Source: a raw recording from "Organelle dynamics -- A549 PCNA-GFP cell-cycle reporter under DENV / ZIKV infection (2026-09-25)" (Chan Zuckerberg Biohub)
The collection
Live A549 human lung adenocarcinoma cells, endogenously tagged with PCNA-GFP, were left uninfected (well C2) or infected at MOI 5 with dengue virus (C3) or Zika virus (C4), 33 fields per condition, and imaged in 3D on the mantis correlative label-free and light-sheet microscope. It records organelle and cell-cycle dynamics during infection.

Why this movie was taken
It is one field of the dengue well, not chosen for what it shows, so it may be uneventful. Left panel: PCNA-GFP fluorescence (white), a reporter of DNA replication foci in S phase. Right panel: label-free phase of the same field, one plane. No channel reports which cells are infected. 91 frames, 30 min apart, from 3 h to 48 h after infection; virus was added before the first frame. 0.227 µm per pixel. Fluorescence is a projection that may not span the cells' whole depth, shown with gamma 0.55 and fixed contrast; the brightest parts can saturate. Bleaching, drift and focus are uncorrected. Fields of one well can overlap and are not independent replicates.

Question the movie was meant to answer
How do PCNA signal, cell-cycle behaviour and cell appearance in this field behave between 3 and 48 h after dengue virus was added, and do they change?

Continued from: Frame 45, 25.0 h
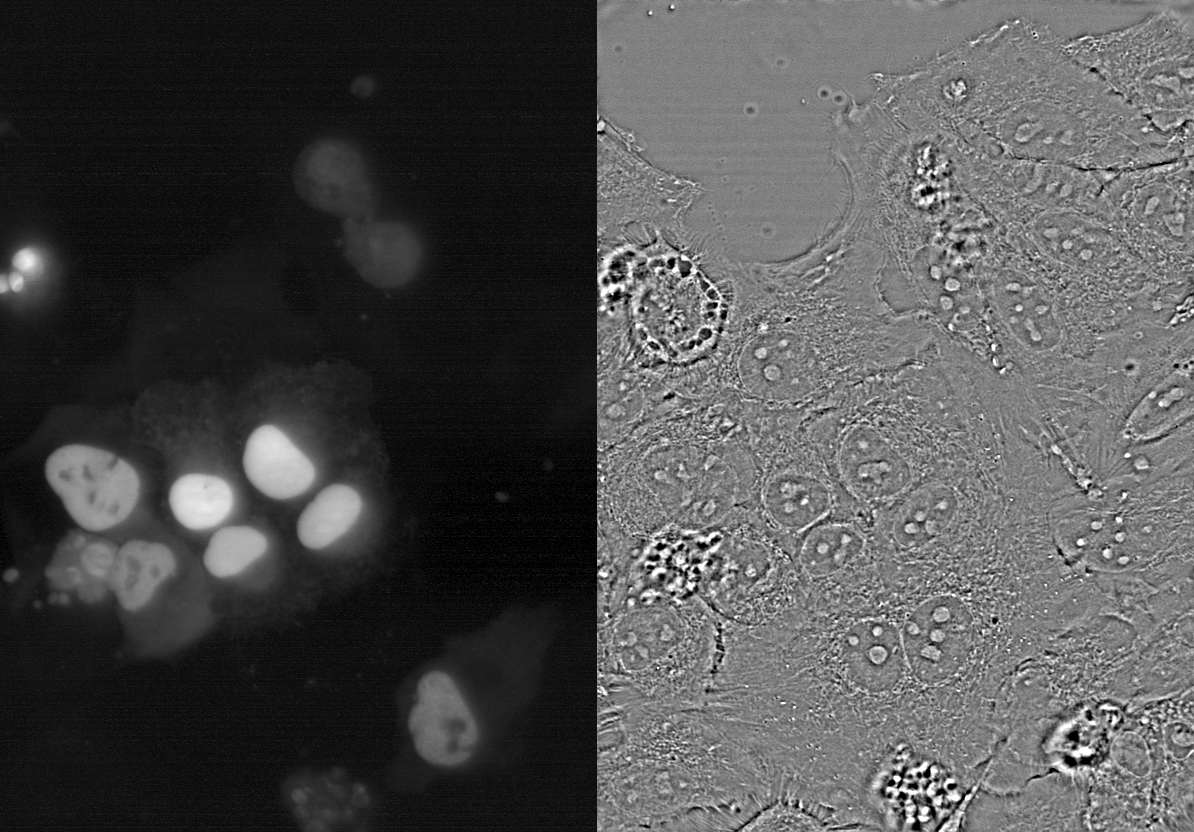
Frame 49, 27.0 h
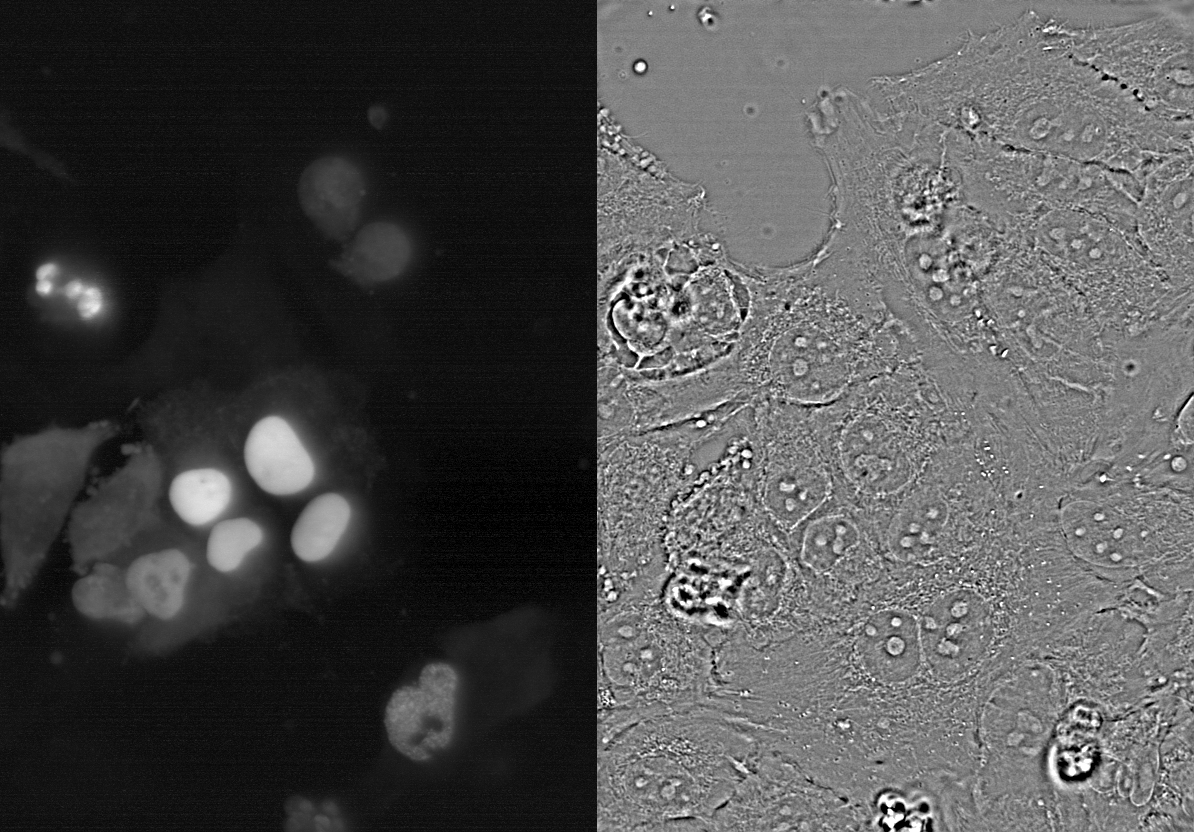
The left cell completes mitosis. Its smooth nucleus rounds and turns mottled by 26.0 h. By 26.5 h the cell is spherical, with PCNA spread throughout and a faint dark oblique band, consistent with envelope breakdown and a metaphase plate. G2 thus lasted roughly 4 h, and with about 15 h of S phase the cell kept a schedule like that of uninfected cells imaged the same way. By 27.0 h two daughters have separated and are already flattening. Their PCNA is still diffuse with no clear nuclei, so nuclear import probably has yet to recover.

The lower-right nucleus becomes finely speckled again at 26.5–27.0 h while its nucleoli stay dark, but more weakly than at 19.5–23.5 h. Some clamps have probably reloaded after the gap at 24–26 h, so one interrupted S phase fits better than a new start.

The bright bodies near the left edge split into more compact pieces, consistent with apoptotic nuclear fragmentation. The dead lower-left daughter condenses into a compact remnant, while its sister remains intact and G1-like. The four ER-like descendants are unchanged. Division and death therefore coexist, with infection still unassigned.

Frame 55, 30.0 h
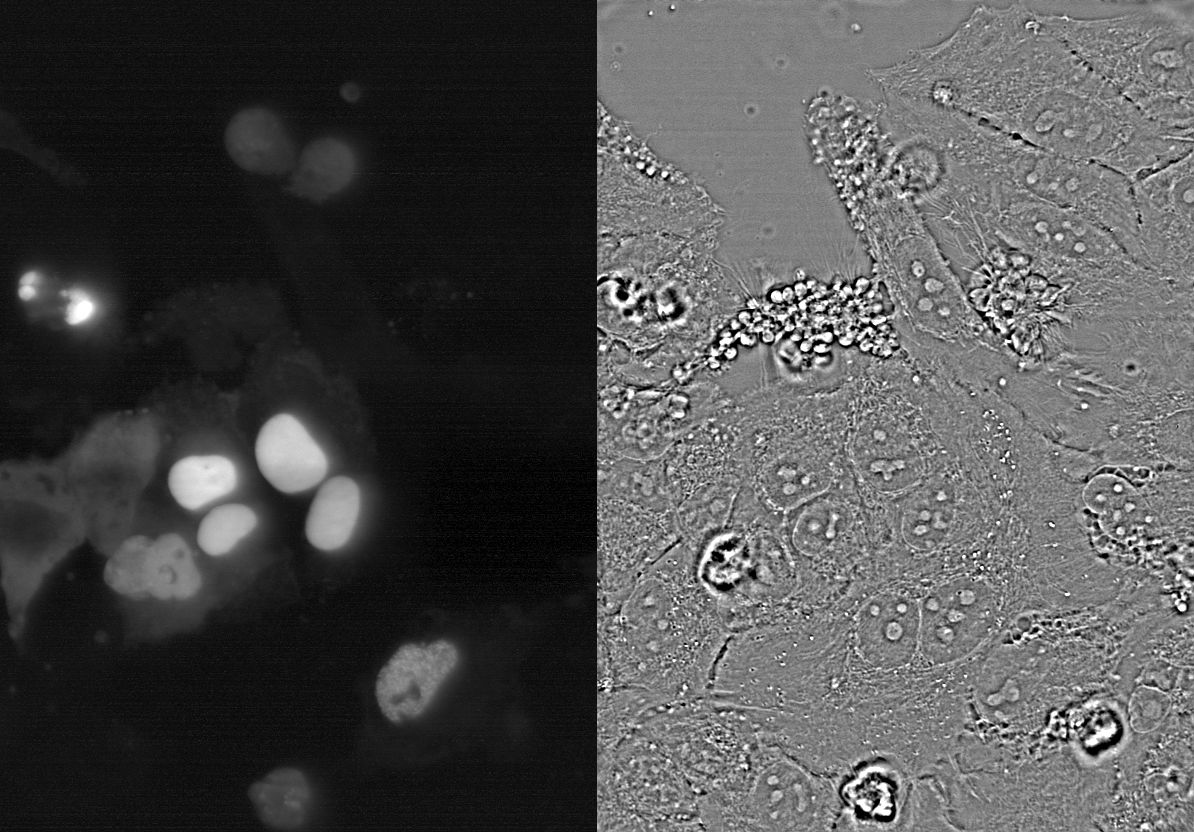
Several cells near the open gap begin to collapse almost together. A flat cell at its border with an intact nucleus until 29.5 h contracts into a dense bleb cluster on retraction fibres by 30 h. A slender neighbour, blebbing at its tip from 29 h, becomes studded with blebs, and a cell behind it also retracts. Apoptotic actomyosin contraction is likely, but earlier blebs were reversible, so death is not yet certain. Viral cytopathology, interferon, signals from dying neighbours or phototoxicity could contribute.

The left cell's daughters have spread, yet three hours after division their PCNA remains mostly cytoplasmic with dimmer, probably nuclear, regions. The earlier lower-left daughters regained nuclear PCNA within about half an hour, so poor import or retention is possible.

Replication continues at lower right, where nuclear foci sharpen and cytoplasmic GFP falls, supporting S phase. An unlabelled lower-left cell rounds at 28.5 h and flattens by 29 h, probably after dividing. The ER-like descendants remain intact and without foci.

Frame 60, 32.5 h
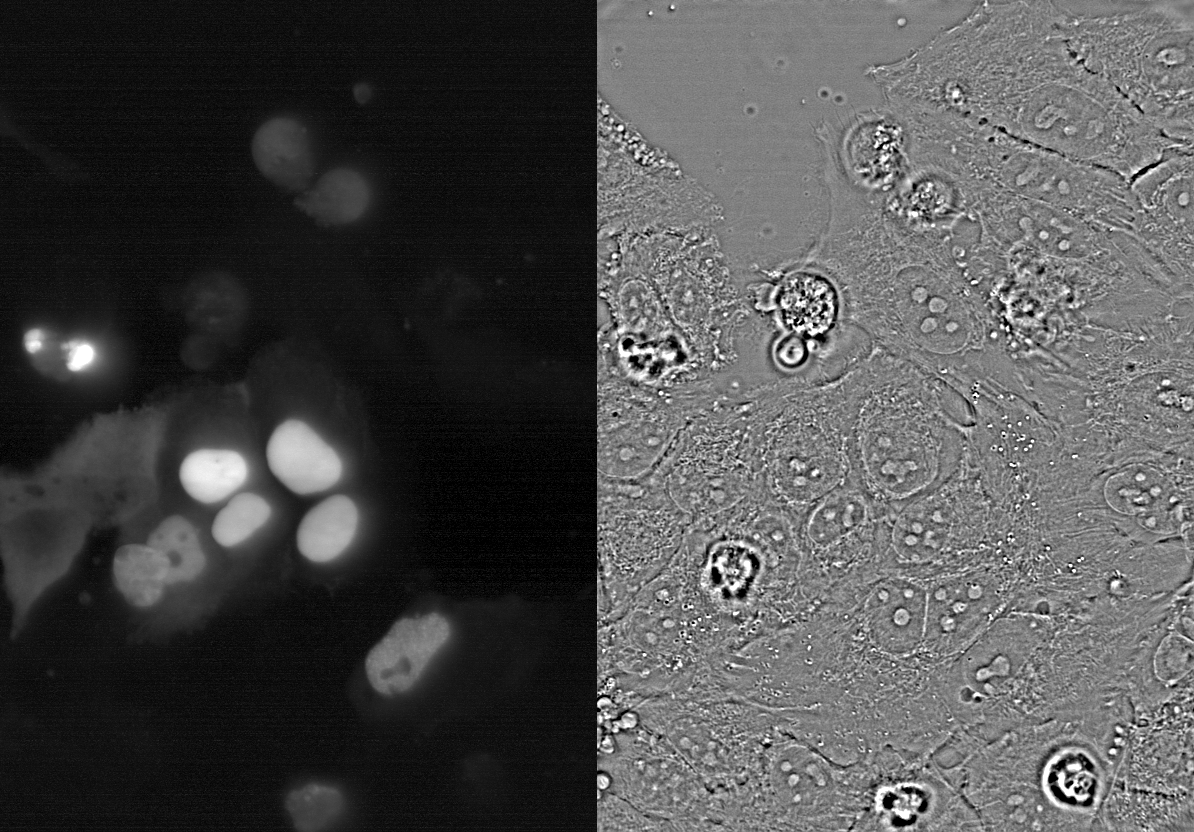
Blebbing proves survivable in some cells but not in others. The cell beside the gap keeps contracting, sheds its surface blebs by 31.5 h and stays a granular sphere with an attached bleb, without respreading. That makes death likely. Its slender neighbour loses its blebs by 30.5 h and remains flat with an intact nucleus, so I correct my reading of a shared collapse: that one was probably retracting reversibly. The cell behind it remains ruffled and unresolved.

The lower-right replicating cell also recovers. Bubbly edges surround it at 30.5–31.5 h and then subside, while its nucleus keeps PCNA speckles and a dark nucleolus, so S phase continues through the disturbance.

The lower-left daughter still has intact G1-like PCNA; the rounded lobe separating from it matches her dead sister's remnant, which may be clinging to the cell or engulfed.

The left daughters' PCNA is still mainly cytoplasmic 5.5 h after division, strengthening the case for poor nuclear import or retention. The ER-like descendants are unchanged, and infection is still unassigned.

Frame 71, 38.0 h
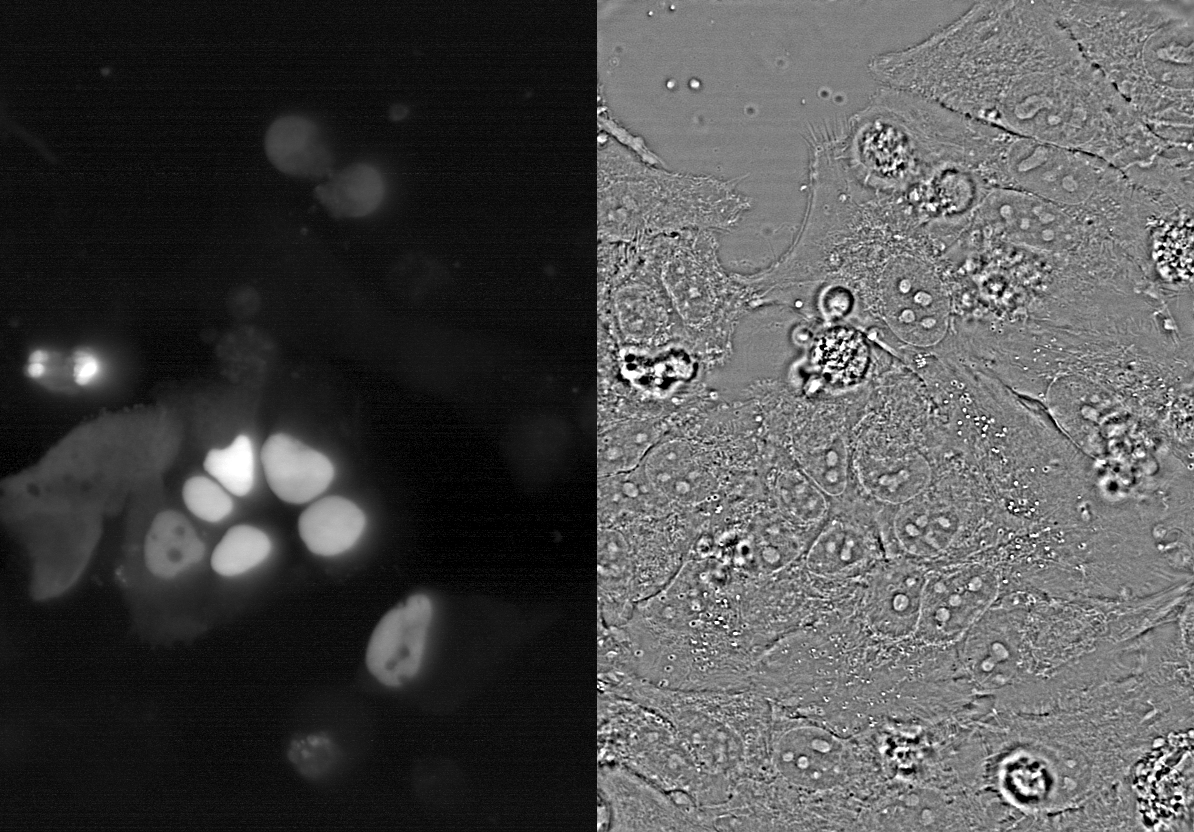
One ER-like descendant divides, so this lineage is still cycling late in the dengue well. It rounds by 33.5 h and GFP floods the whole cell, showing envelope breakdown. By 34.5 h two daughters have already concentrated GFP in their nuclei. One nucleus stays bright and lobed, possibly from faulty segregation or nuclear reassembly. The mother cycled without visible foci, so this GFP probably does not report replication. Its earlier shift from ER to nucleus, begun before about 15 h, resembles an ER-anchored reporter that dengue protease cuts free, which starts entering nuclei about 8 h after infection in other cells [PMC9640912]; none is listed here.

The lower-right nucleus loses its remaining speckles by about 34 h, roughly 14.5 h after S-phase entry and including the earlier gap. Its texture only faded, with no coarse late-S pattern, so it may be in G2 or may have stopped with replication incomplete. The left daughters remain largely diffuse 11 h after division.

The dead sister's remnant loses its GFP between 34.5 and 35 h and breaks into granules, probably by rupture or degradation; the survivor remains G1-like. Unlabelled cells collapse into granular clusters along the right margin, so death continues, its cause unassigned.

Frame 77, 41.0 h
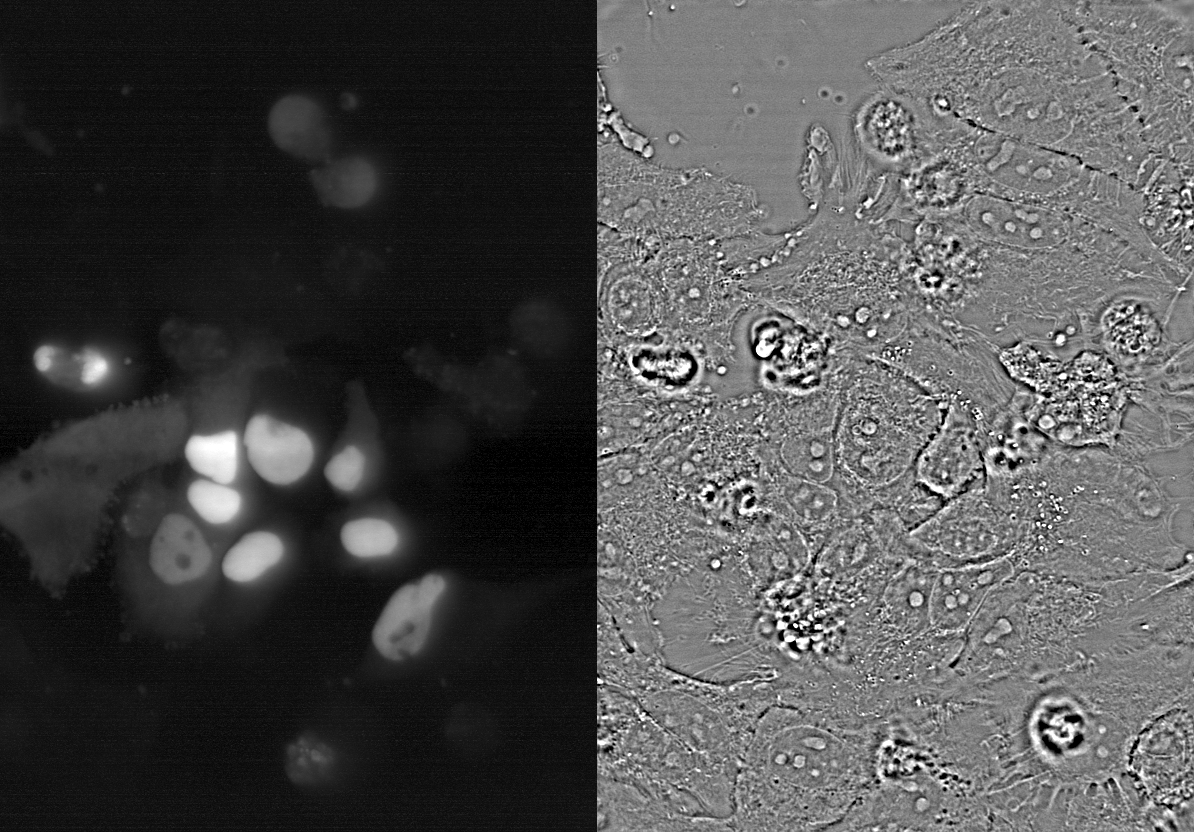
Another ER-like descendant completes mitosis, bringing this lineage to six cells. It still has a smooth nucleus at 39.0 h, is a sphere uniformly filled with GFP by 39.5 h, and has a plate-like chromosome line at 40.0 h. Two ragged daughters separate by 40.5 h and concentrate GFP in their nuclei by 41.0 h, one still with visible cytoplasmic signal. In this lineage's first mitoses GFP lay on membranes around dark chromosomes, so its now even spread supports release of a soluble, nuclear-importing form. A viral protease reporter would fit, but that remains a guess.

This rapid import contrasts with the left daughters, whose PCNA is still diffuse 14 h after division; their edges now bead, perhaps from retraction or early blebbing. The lower-right nucleus has stayed smooth for about 7 h, longer than the 1.5–4 h G2 of the other tracked cells here, so it may be arrested.

Death probably continues: unlabelled cells collapse into bleb clusters on the right by 39.0 h and below the G1-like daughter by 41.0 h. Infection remains unassigned.

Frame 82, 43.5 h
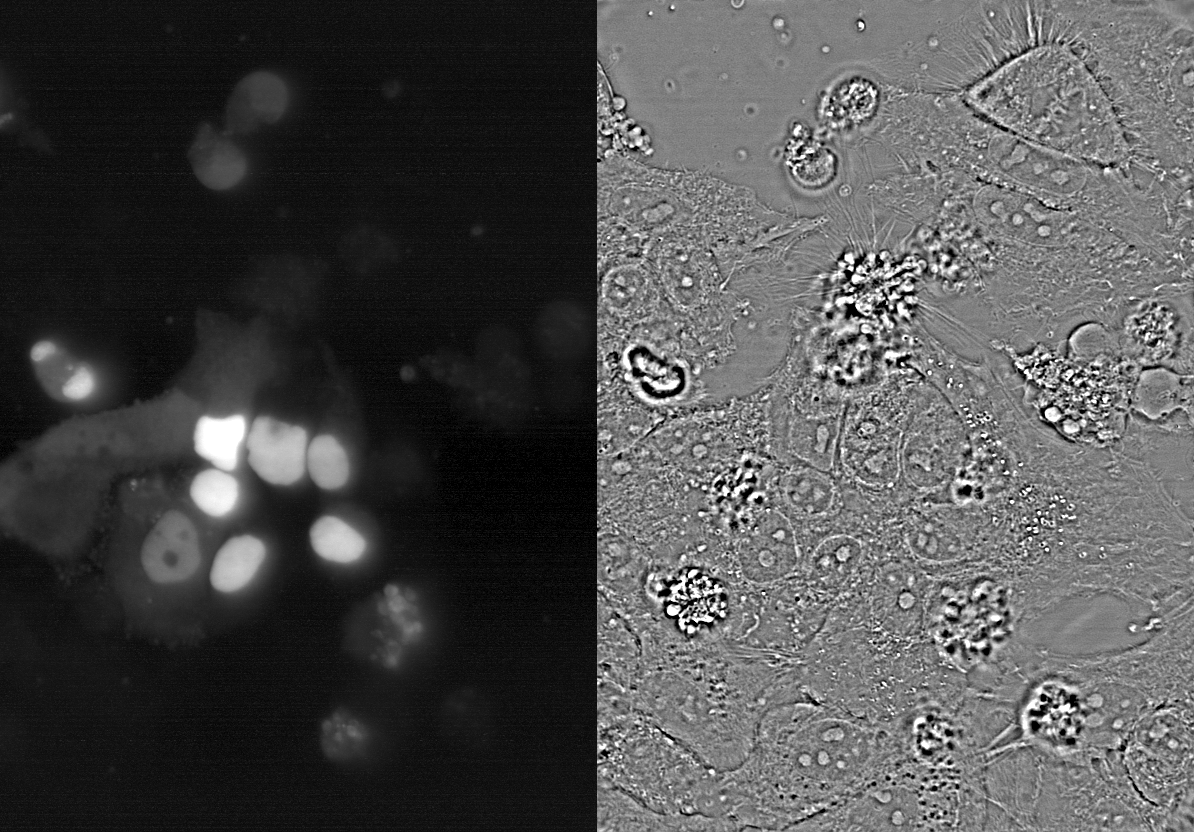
The lower-right cell probably dies without a visible mitosis. Its lobed nucleus keeps smooth PCNA and dark nucleolar gaps until 42.5 h. By 43.0 h the cell contracts into a bleb cluster around a crumpled nucleus, and by 43.5 h the PCNA is dim and broken into small bodies. This collapse within an hour resembles apoptosis. It follows some 8.5 h of smooth PCNA after an interrupted S phase that showed no coarse late pattern, so the cell may have been arrested in G2 or with replication unfinished. Infection or imaging stress could underlie that, but the cause is unproven.

A flat cell bordering the gap also balls into blebs on retraction fibres by 42.5 h and does not respread, so death is likely. A cell farther right along that border contracts at 43.5 h, entering mitosis or detaching.

The left daughters stay alive with diffuse PCNA about 17 h after division, and one spreads toward the gap, so their beaded edges were not early death. The lower-left daughter still looks G1-like about 27 h after birth, suggesting arrest. All six ER-like descendants survive, the newest pair now with smooth oval nuclei.

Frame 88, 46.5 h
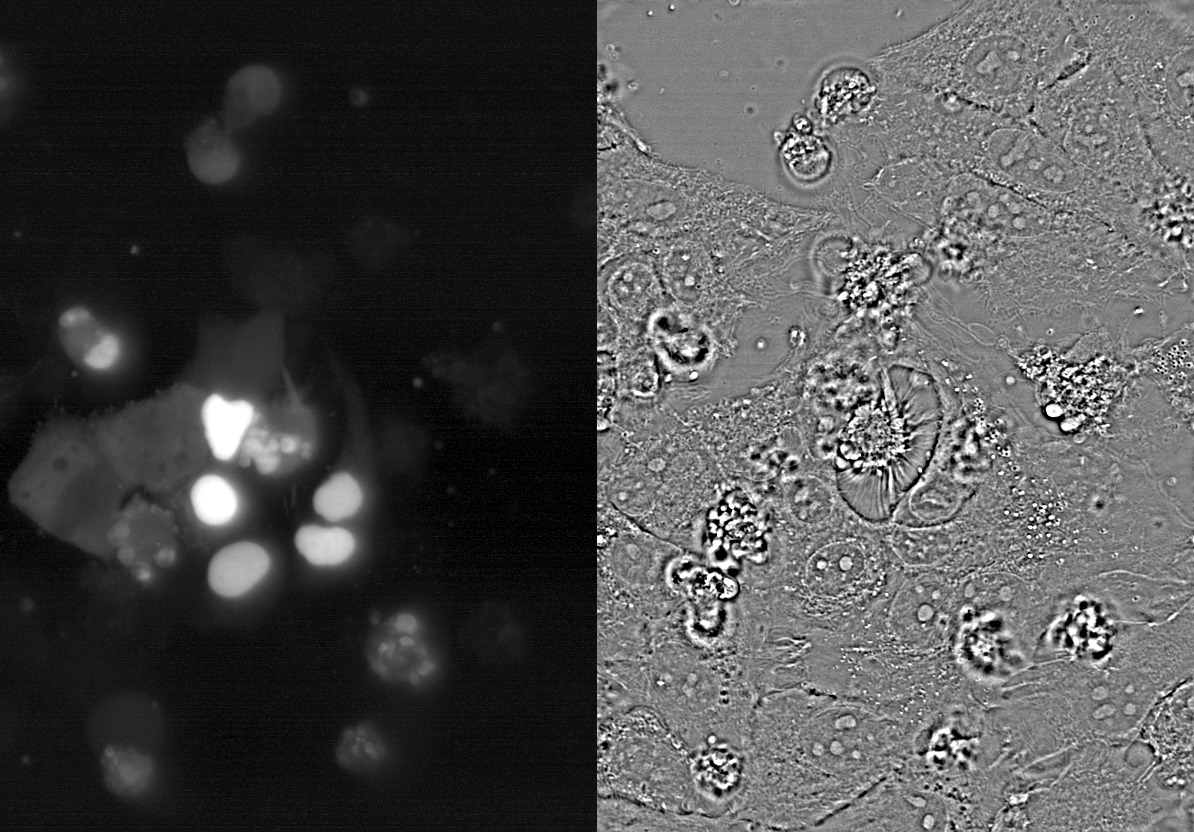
Apoptosis-like death now reaches two cells that had long survived. The lower-left daughter keeps an intact, G1-like PCNA nucleus until 44.0 h, about 28 h after birth. By 44.5 h its PCNA has broken into round bodies, and the cell then becomes a shrunken ball with blebs, so its probable arrest ended in death without visible replication or mitosis.

The ER-like lineage loses its first member. The broad nucleus beside the brightest one is intact at 45.5 h, pinches into lobes at 46.0 h and is fragmented by 46.5 h, as the cell contracts on retraction fibres. Caspase-driven nuclear breakdown and actomyosin contraction probably underlie both deaths. Nuclear GFP did not mean imminent death: this cell carried it for about a day and five relatives survive.

The contracted gap-border cell gives way to flat cells by 44.0 h, so it did not detach; its plate-like centre at 43.5 h favours division. The left daughters live on with diffuse PCNA. Infection remains unassigned.

